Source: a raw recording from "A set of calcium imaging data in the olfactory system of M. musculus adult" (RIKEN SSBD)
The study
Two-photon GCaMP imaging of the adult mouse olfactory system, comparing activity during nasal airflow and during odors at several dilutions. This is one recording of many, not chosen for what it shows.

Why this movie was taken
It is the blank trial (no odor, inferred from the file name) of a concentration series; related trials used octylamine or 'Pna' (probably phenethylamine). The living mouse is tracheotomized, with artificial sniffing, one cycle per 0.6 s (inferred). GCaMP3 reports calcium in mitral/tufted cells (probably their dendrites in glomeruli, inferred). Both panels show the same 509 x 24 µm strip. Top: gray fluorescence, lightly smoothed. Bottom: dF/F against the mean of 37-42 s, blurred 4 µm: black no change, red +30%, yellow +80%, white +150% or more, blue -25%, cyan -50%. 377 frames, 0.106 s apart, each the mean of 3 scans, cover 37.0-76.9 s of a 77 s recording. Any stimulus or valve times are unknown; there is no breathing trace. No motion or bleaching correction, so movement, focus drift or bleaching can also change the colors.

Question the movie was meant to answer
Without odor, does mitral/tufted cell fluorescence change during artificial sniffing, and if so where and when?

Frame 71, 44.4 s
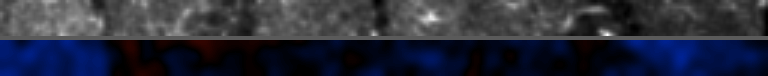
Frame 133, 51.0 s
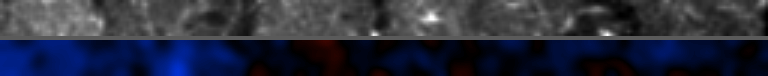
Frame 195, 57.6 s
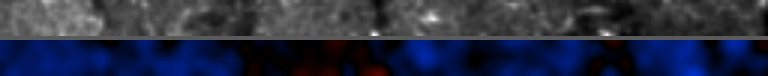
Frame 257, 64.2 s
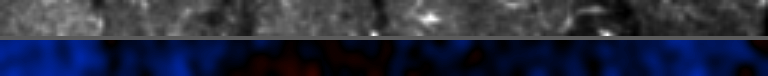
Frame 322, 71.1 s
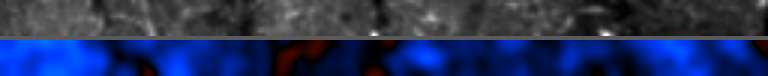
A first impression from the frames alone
Blank trial shows a patterned change during the time an odor would be delivered. From 55.2 to about 61.5 s the compact spot and the neuropil beyond it sag by about 5%. The brightest neuropil has two large crests at 55.6 and 56.1 s (the first is the strongest late band in the kymograph), and the far end rises from 57.9 to about 60.3 s. The notes place odor responses of related trials at about 55.1-62 s. Valve-linked flow change, trace odor with lateral inhibition, or coincidence with spontaneous drift could explain it. If valve-linked, weak inhibition and excitation at low odor concentration in this series cannot be read without subtracting the blank.

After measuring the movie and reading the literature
"No-odor" trial still changes olfactory activity at valve time
In the single no-odor trial available from one mouse, two neighboring patches of the brain's smell center dimmed abruptly by about 4-5% for six seconds, in the same window in which four odor trials respond, so something about the blank delivery probably reaches the brain, though the cause is untested.

The decisive tests cannot be run here: there is one blank, one mouse, and no valve, flow or odor-sensor trace. What follows is therefore a description of 1 of 1 blanks, with an inferred cause.

In that trial two of six regions, the compact spot and the neuropil beyond it, lose about 5% and 4% of their fluorescence for six seconds and then recover. The change is a box rather than a slow sag: it goes down at about 55.4 s and up at about 61.5 s, each within about one sniff. Every pixel column in the two regions (48 of 48) drops below its own earlier minimum, and none of 142 columns elsewhere does. The swing with each sniff shrinks by about a quarter. The onset step in the spot alone only just exceeds spontaneous steps; the offset and the six-second mean are clearer.

The first reader's other parts are weaker. The brightest neuropil does give its two tallest crests at 55.6 and 56.1 s, once. The far-end rise is visible but no larger than spontaneous bumps allow when the window is not chosen afterwards (5.35 against 4.53).

Movement, bleaching and the averaging of scans cannot easily make a reversible six-second box in two regions, although focus was not measured and events before 37 s are not in the excerpt.

Timing points to delivery. All four odor trials suppress the spot from 55.3-55.9 s, three of four also the neuropil beyond it. The blank pattern resembles odor suppression even after allowing for baseline brightness (r = 0.64-0.82), and the loss at 70.4 s, when sniff modulation ends and airflow presumably stops (r = 0.91). Against this, the blank ends 0.6-1.1 s earlier than three odor trials. I put delivery-linked at 0.9.

Mechanism is open. Uniform loss of flow does not fit, because the brightest neuropil loses most when airflow stops yet its mean does not fall in the window; its amplitude is at the low edge, however, and its sniff phase is slightly delayed. Trace odor fits the pattern, but the visible far-end rise comes about two seconds too late to be its source. Unequal sensitivity to flow and a cleaner blank line also remain.

The nearest paper opened, on tracheotomized rats, found that lower flow without odor reduces mitral firing and that some cells feel air, but its blanks gave no response. What is left as new is one counterexample in calcium imaging. Practically, the spot drops 5.5 points here without nominal odor against 7.5-14.2 with it, so weak inhibition in this series should be read against several blanks.

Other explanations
1. Spontaneous drift: about 0.07 for the D/E box; about 0.5 for the F rise; cannot be excluded for A's two crests. Against, for D/E: box far outside 5-movie pre-odor range, two edges both in the odor window. 
2. Bleaching, movement, focus: about 0.02. Against: recovery within about a sniff, no shift, A mean unchanged. Axial movement cannot be measured directly in a single plane. 
3. Uniform fall in nasal flow: for, sniff amplitude falls in D, E and slightly B, with A at the low edge. Against: A loses about 19% at 70.4 s but its window mean does not fall against flanks. Unequal sensitivity is not excluded. 
4. Trace odor or solvent with lateral inhibition: for, odor-like D/E pattern; octylamine signal persists at 71-77 s (F +42 to +44%). Against: F rises about 2.4 s after the sag and insignificantly, so it is not the visible source; A bursts at onset where P trials dip. If suffix _1 is trial order, carry-over within this series is less likely. 
5. Cleaner blank line removing background odor: for, immediate loss without certain excitation. Against: does not predict A's burst.

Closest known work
Nearest opened: PMC3027679 (Courtiol 2011), tracheotomized rats with imposed nasal airflow. Same: 12 of 45 mitral cells air-sensitive without odor; lower flow lowers mean spontaneous rate (41 to 24 Hz). Differs: electrophysiology, and their blanks never gave a bulbar response. Left as new: one blank here does show a box-shaped, region-selective drop in the odor window. 
PMC13116878 (opened, passages): basal glomerular activity depends on airflow and differs between glomeruli; clean air made no significant change. No blank window at sniff resolution in the passages read. 
PMC6397952 (opened, passages): flows and impedances equalized to minimize valve pressure transients. 
PMC11908152 (opened, passages): suppression in mitral/tufted glomeruli grows with excitation by odor. 
PMC8691435 (abstract only): clean air pulses evoke glomerular patterns in honeybee. 
PMC6056506 (abstract only): sensitive amine receptors set thresholds; background for trace amine.

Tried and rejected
Registration and duplicate frames: no jump (44-px values in O trials are mis-registrations caused by the bright response). 
Raw-data processing: each frame averages 3 scans (0.106 s), which blurs but cannot create a 6-s box; the 4-um blur mixes neighbors but D and E are wider; the 37-42 s reference only shifts a trace by a constant; the offset left in and the gray contrast change percentages, not the shape; the 37-76.9 s excerpt hides anything earlier, so spontaneous boxes of this kind before 37 s cannot be ruled out. 
Whole-field sniff delay in the blank: rejected, D, E and B phases stay in their earlier ranges. A is delayed 14 ms (earlier -10 to +5) and 17-44 ms in 4 of 4 odor trials; not explained. 
Least-residual step fits gave spurious edges in some movies, including a wrong blank offset of 63.85 s, and were replaced by the largest-step search. 
F rise tested with free window width: not significant. B sag: within range. 
Positive control: the same step fit finds D suppression in 4 of 4 odor trials.

